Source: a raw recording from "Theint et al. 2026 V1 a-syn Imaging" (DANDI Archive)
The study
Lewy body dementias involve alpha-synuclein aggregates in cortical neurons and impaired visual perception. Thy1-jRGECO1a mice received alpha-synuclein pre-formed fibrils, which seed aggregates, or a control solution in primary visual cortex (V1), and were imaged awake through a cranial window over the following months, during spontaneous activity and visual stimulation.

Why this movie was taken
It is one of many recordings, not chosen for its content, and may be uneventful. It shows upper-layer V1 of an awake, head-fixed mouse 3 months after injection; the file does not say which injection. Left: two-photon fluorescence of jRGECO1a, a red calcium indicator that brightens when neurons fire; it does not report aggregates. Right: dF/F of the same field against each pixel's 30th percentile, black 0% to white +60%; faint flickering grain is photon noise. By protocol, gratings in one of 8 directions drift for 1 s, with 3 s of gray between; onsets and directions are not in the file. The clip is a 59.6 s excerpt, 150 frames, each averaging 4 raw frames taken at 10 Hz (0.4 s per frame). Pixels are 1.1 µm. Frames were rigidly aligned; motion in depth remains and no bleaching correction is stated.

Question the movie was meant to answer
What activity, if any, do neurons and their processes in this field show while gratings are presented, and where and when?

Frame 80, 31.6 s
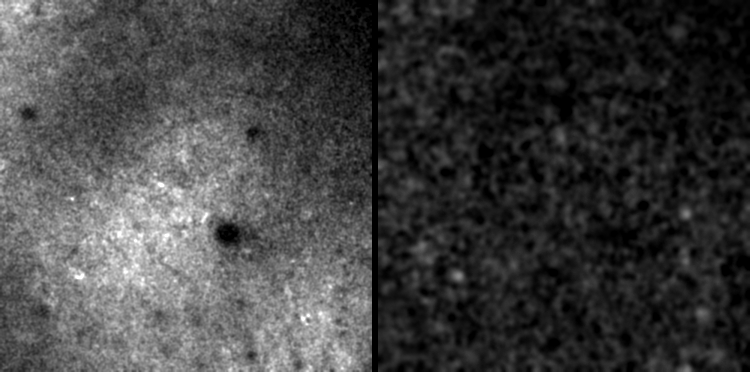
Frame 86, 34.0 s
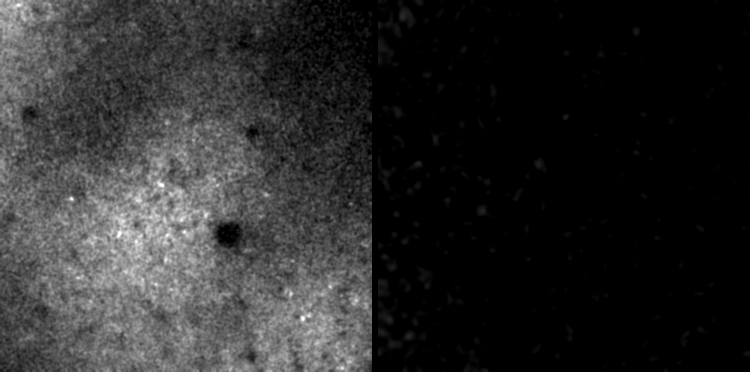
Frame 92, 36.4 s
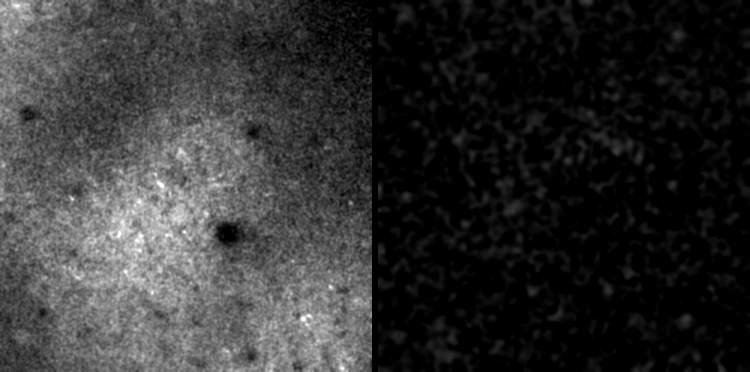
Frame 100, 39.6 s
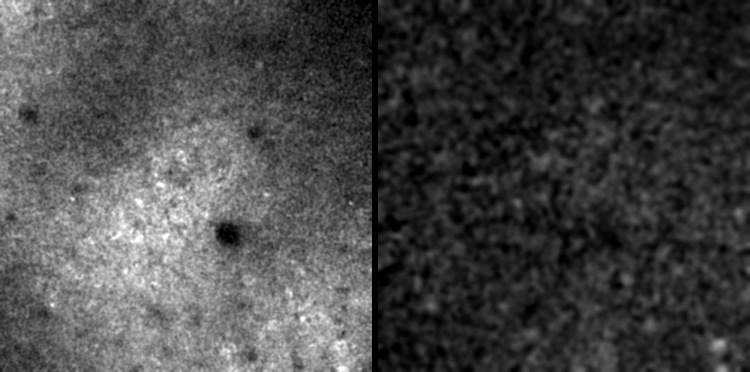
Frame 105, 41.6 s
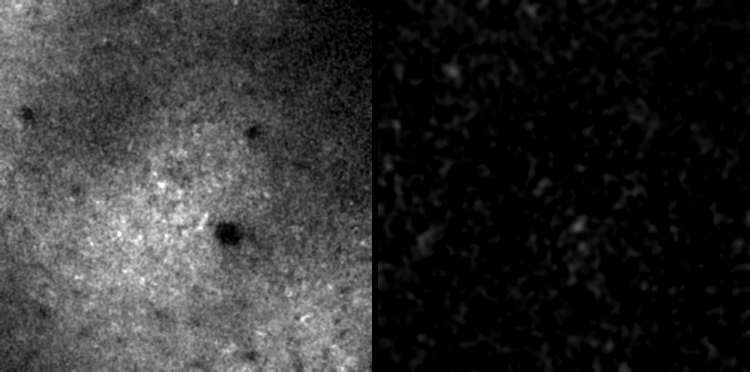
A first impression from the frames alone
The neuropil response may have two rises per 4 s cycle, split by a regular notch. Several cycles show two rises about 1 to 2 s apart: 35.6 and 37.6 s, 39.2 to 39.6 and 40.8 to 41.2 s, 43.2 and 45.2 s, 55.6 and 56.4 to 56.8 s. The dips between them, near 32.0, 36.4, 40.0, 44.0 and 56.0 s, also fall at nearly one phase; earlier lows or dips at 4.0, 12.0, 16.0 and 24.0 s fall there too. A simple fold gives one broad high period that would hide this. Responses to both onset and offset of a 1 s grating are plausible, but a rebound, arousal or screen light could also produce two peaks. The cycles at 8.0 and 52.0 s do not show the notch.

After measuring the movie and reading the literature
Background glow in visual cortex may rise twice
The background glow in this mouse's visual cortex follows the 4 s rhythm of the striped patterns and on average looks split into two humps, but a one-minute clip cannot show that the split is real, and none of three other striped-pattern recordings shows it clearly.

The decisive test could not be run: without onset times, the second rise cannot be tied to grating onset or offset. The direct test that could be run, whether the cycle has a second peak, did not reach significance.

What is kept is that whole-field brightness, neuropil included, follows the 4 s protocol in 4 of 4 grating movies, two of them from this mouse, and not significantly in 2 of 2 black-screen movies. Grating-driven, field-wide neuropil activity is established in mouse V1.

The double shape is suggestive. The 4 s average has humps of 6.3% and 3.8%, 1.2 s apart, around a notch of -0.9%, with standard errors near 2% and a deeper trough of -7.9% later. A simple fold therefore shows it, contrary to the reader. It recurs in both halves, odd and even cycles, all quadrants and with cells masked, yet only 8 of 14 cycles have a clear notch. One hump plus noise gives a second peak this large 24% of the time. That test would find a true notch of this size only half the time, so the notch is unproven rather than refuted. At fixed phase it reaches t=-2.2, but -1.2 in the earlier half. A one-trough model ties with a two-feature model, and a template from later cycles fits earlier ones no better than when shifted by 2 s.

The 2 s power does not settle it: it is present in all four grating movies, as expected of any brief repeated event. The harmonic phase here, 176 degrees, fits two humps or a sharp trough. The same mouse's other grating recording looks single-peaked, but two other mice are intermediate. No other movie has a significant second peak: 0 of 3 grating, 0 of 2 black-screen.

Processing could contribute. Averaging four raw frames aliases 2 or 3 Hz signals to 0.5 Hz at 18-25% strength. Lateral shifts carry no such rhythm; depth motion may add to the 4 s cycle. A small screen leak is not excluded, since the locked part has a somewhat larger offset than the unlocked part.

Onset-plus-offset responses would be physiologically ordinary, and the indicator is fast enough. The nearest paper opened reports early and late V1 responses to grating flashes, but no evident late response above 200 ms. Arousal is untested.

The trial-locked cycle is seen; the notch is unproven and its cause untested. The source paper could not be opened and the record does not mention it. Trial-aligned 10 Hz data, or varied grating duration, would decide.

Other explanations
1. Onset plus offset responses to the 1 s grating: hump spacing 1.2 s is near 1 s, and the indicator's cell half-decay of 110-180 ms permits it. Against: not significant, 0 of 3 other grating clips. Onset times and duration dependence untested. About 20%.
2. Locked arousal, movement or late rebound: no behavioural data. Residual x-y shifts lack 0.25 and 0.50 Hz power (0.002-0.014, mean bin 0.013); pattern correlation lacks 0.50 Hz (0.002) but has some 0.25 Hz (0.083), so depth motion may add to the 4 s cycle. About 10%.
3. Averaging artefact: 2 or 3 Hz signals alias to 0.50 Hz in 0.4 s frames, reduced to 25% and 18%. Grating temporal frequency and breathing are unknown; only the 10 Hz data could test this. About 5%.
4. Screen light leak: offset-like part of about 1.8 raw units, and the intercept of the locked part is larger than of the unlocked part (0.58 vs 0.40), which favours some leak. But in the darkest 3% of blocks it is 0.50 vs 0.42, and in the same mouse's second grating clip 0.37 vs 0.29, with 0.30 in black-screen: small at most. About 5%.
5. Bleaching, saturation, display: 0.06% of pixels at maximum, 0.5% at minimum; detrending keeps the shape; panels agree at r=0.97. Not the cause.

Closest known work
Nearest: PMC4537103 (opened): awake mouse V1 shows an early and a late (>0.4 s, about 2 s long) response to grating flashes, and mentions a known, shorter OFF response. Same: two-part response to gratings in V1. Differs: 50 ms flashes, patch/LFP and cell-body Fura 2; no evident late LFP for flashes over 200 ms, against that mechanism for 1 s gratings.
PMC5519560 (passages opened): neuropil in mouse V1 responds strongly and reliably to moving gratings, coherent over at least 200 µm. Differs: OGB/GCaMP6s, 600 ms gratings; no double peak in the passages read.
PMC6181368 (passages opened): Thy1-jRGECO1a cells in V1 follow a 1 Hz grating; half-decay 110-180 ms. Differs: anesthetized, cells, modulation by temporal frequency, not trial onset and offset.
Left as new: only an unproven two-hump shape of jRGECO1a neuropil in one recording.

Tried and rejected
- 0.50 Hz power as proof of two rises: rejected, any sharp single event per 4 s gives it.
- Aligning by recording start: main troughs fall at about 1.2-2.0 s in all four grating movies, but peaks do not coincide and no shared trigger is documented, so no onset was assigned.
- Leak test by intercept of amplitude against brightness: ambiguous because the dark offset is uncertain; supplemented by the locked/unlocked comparison.
- Cell masking, bright tissue, quadrants: shape unchanged, so not a few cells or one corner.
- First principal component of fine pattern, r=-0.84 with brightness: not used; normalising with an imperfect offset could create it.
- Half-half correlation of the harmonic residual: 0.41 in main, 0.76-0.91 in other grating clips, but 0.71 in one black-screen clip, so not specific.

